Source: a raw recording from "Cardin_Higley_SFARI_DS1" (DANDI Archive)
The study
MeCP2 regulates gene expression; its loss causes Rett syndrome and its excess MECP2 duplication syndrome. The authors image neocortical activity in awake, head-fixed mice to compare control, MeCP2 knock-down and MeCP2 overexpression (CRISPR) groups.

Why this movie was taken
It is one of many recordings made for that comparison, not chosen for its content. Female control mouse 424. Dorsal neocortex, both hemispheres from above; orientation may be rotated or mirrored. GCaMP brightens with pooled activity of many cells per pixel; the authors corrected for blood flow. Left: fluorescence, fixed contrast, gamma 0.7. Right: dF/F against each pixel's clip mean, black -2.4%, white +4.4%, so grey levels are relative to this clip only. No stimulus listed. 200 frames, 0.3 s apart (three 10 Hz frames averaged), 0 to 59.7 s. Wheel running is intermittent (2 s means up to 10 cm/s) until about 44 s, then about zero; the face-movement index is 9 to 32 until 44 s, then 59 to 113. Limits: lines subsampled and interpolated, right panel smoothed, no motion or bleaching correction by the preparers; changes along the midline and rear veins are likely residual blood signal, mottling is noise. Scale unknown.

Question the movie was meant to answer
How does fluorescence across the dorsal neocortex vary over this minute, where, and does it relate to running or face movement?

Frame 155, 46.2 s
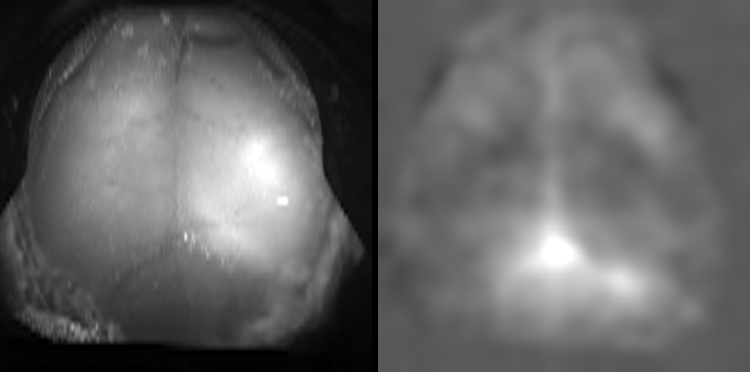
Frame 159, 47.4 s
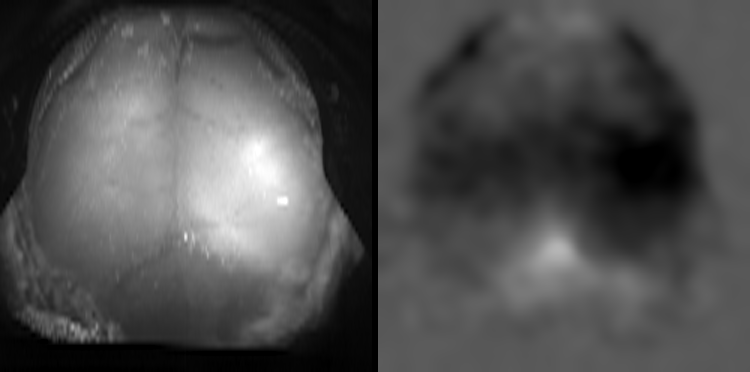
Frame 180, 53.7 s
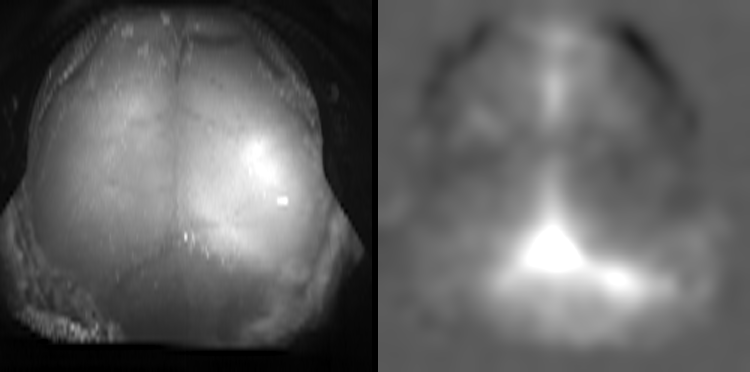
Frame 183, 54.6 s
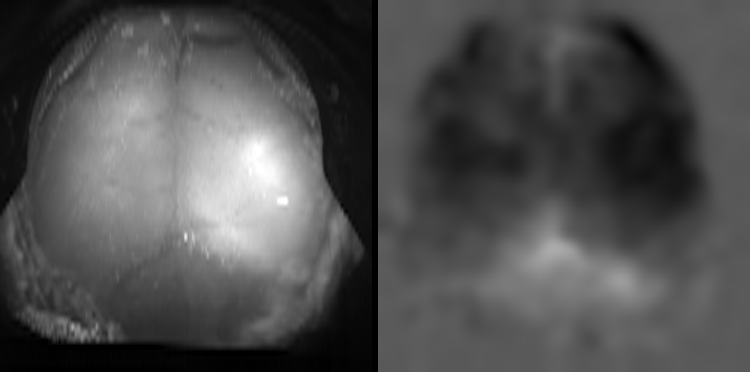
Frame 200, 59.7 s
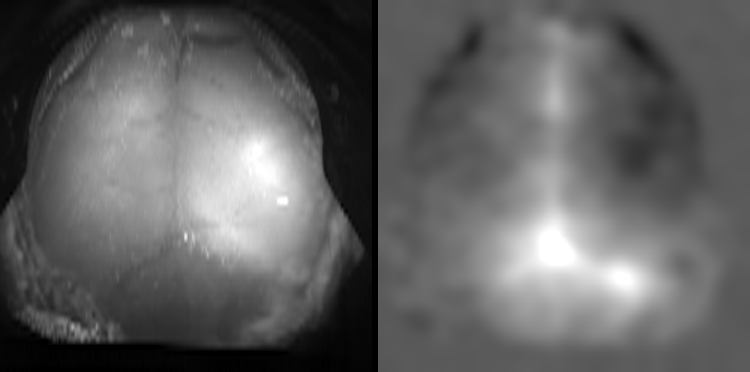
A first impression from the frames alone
The dip during strong face movement is centred lateral to the patch that rises during running. At 47.4-47.7 and 54.6 s the dark focus lies more lateral than the running-bout peaks at 13.5, 24.0 and 35.7 s. It has a shallower partner opposite, posterior cortex is spared, and a small dip remains at 59.7 s. Withdrawal of running drive should lower the running patch itself, so an offset focus may be a different process. Local suppression in orofacial or whisker cortex during a stereotyped face behaviour is one possibility, though strong face movement would ordinarily be expected to raise activity there. The sinuses are bright at these times, so simple spread of sinus darkening does not explain it. Arteriole dilation in sensory cortex remains a strong alternative. The offset is seen in the frames; its cause is inference.

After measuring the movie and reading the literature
Side cortex dims during still, vigorous face movement
In both recorded episodes (two mice) in which a nearly still mouse moved its face vigorously, the outer strip of the imaged brain surface dimmed on both sides more than in quiet pauses of the same movie; whether nerve cells became less active or blood in the tissue increased cannot be told.

What cannot be tested comes first: there is no reflectance channel, GFP control, face video or axial-motion measure, so the cause stays open. What can be counted is two episodes of strong face movement on a near-still wheel, in two mice (one control, one knock-down). Lateral cortex darkened in both.

In mouse 424, running bouts brighten one paired patch at nearly the same pixel each time. After 46 s the mouse stops, its face index rises to about 100, and after a broad flash the cortex dims. The first reader said the dip is centred lateral to the running patch. The centroid is about 25 pixels further out in the bright hemisphere and 17-29 in the other, also without display damping. But the patch itself falls as far as the lateral strip (-1.66 and -1.68%), and at frame 165 the centroid is on the patch. The dip is a plateau.

The unusual part is lateral participation. In earlier troughs medial cortex fell about 1% and lateral 0.2-0.3%. A relation fitted on 0-22 s predicts held-out 22-44 s within about 0.3%, yet misses the dips by -1.3 to -1.5% on the right and -0.6 to -0.9% on the left. In 2-s bins, 6 of 7 strong-face bins lie below all weak-face bins of the movie on both sides.

Movie 858 repeats it in its one episode: both lateral strips darken, whereas later quiet standing lowers mainly medial cortex. By bins it is 1 of 2, since one contains the onset flash; together 7 of 9. No other opened movie has strong face movement. Their 2-s bins are mostly near zero, but 885 reaches -1.0 on one side without it, so such an excess is not exclusive to face movement.

Several measurements speak against direct suppression by face movement. The strongest face bin has the smallest excess, the second dip falls in the weakest face bin after 46 s, and the relation with weaker face movement has opposite sign in different movies. The dips trail brightenings by 1-2 s, and the excess runs to the window rim.

I favour a blood-volume residue (60%), in line with movement-driven dilation (PMC8802326) and activity-independent fluorescence changes (PMC12119086). Against it, the data are already corrected, and lateral signal and sinuses rise and fall together. Suppression of orofacial cortex has a precedent in a learned task (PMC8285666); axial movement is also open, in-plane movement is not.

The observation is partly right. That something other than lost running drive is present is supported by 2 of 2 episodes; that it is neural suppression is not.

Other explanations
1. True fall in pooled activity in lateral/anterolateral sensorimotor cortex after an onset burst, for example during grooming or chewing (about 25%). For: bilateral, in 2 of 2 episodes, dissociates from quiet rest; in 889 more face movement within the weak range goes with lower lateral residual (r=-0.57, -0.60) and in 844 (r=-0.28, -0.65). Against: main's weak bins go the other way (r=+0.40, +0.15), the strongest face bin has the smallest excess, the arc reaches the rim, and face movement normally raises activity there. The behaviour is unidentified.
2. Axial brain movement or jaw-muscle pressure (about 12%). For: rim spots flash to the display ceiling at 44.7-45.0 s then stay dark; PMC12119086 names chewing and licking as strong drivers of brain movement. Against: in-plane shift under 0.1 px, graded recovery, extension well inside the window.
3. Withdrawal of running drive alone: rejected as whole cause; quiet pauses lower mainly medial cortex. It may explain the medial part.
4. Sinus blur lifting medial pixels and pushing the centroid outward: contributes to the centroid offset, cannot produce the absolute lateral fall.
5. Damping, saturation, drift: not supported.

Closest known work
NEAREST OPENED: PMC12119086. Same: behaviour changes widefield fluorescence at sensor-like size with GFP only, heterogeneously over cortex. Differs: locomotion and visual events in V1/ACC. Left as new: a lateral, bilateral low pattern in stationary strong face movement, distinct from the quiet-rest pattern, in 2 episodes.
PMC8802326 (keyword passages): fidgets and movement drive large blood-volume changes with regional sign differences; grooming can be told from the wheel trace. No GCaMP map of this kind in passages read.
PMC8285666 (keyword passages): transient suppression of orofacial sensorimotor cortex in calcium and spikes, with tdTomato control. Similar territory and sign; differs as learned, whisker-triggered, and linked to withholding licking.
PMC10645427, PMC7332290, PMC10238096: keyword passages only; no such dip found there.
Lohani et al. 2022, cited in PMC10238096, was not opened. A study of cortex in grooming head-fixed mice (burst then decline) is a memory lead only; two searches did not find it.

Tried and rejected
Phase correlation returned exact zeros; replaced by a gradient fit with an imposed-shift control. Undamped left-panel dF/F tested display damping. Regression on medial patches and sinuses tested sinus spread (some sinus values clip). First 858 medial boxes were contaminated by sinus, moved in a check. A fit trained on main did not transfer cleanly to 889 (residual SD 0.56 right, minimum -1.16; 0.19 left, minimum -0.39), because gain differs between clips, so each movie was fitted to itself.
Could preparation have produced it? Clip-mean dF/F shifts absolute levels, so only contrasts within a movie are used. Smoothing and line interpolation blur sinus into cortex and can shift a centroid but do not make a separate lateral fall. Averaging to 0.3 s hides heartbeat and fast movement. The authors' blood correction was applied upstream and its local error could produce it; not testable. Each minute is an excerpt holding one episode, so the count is small.

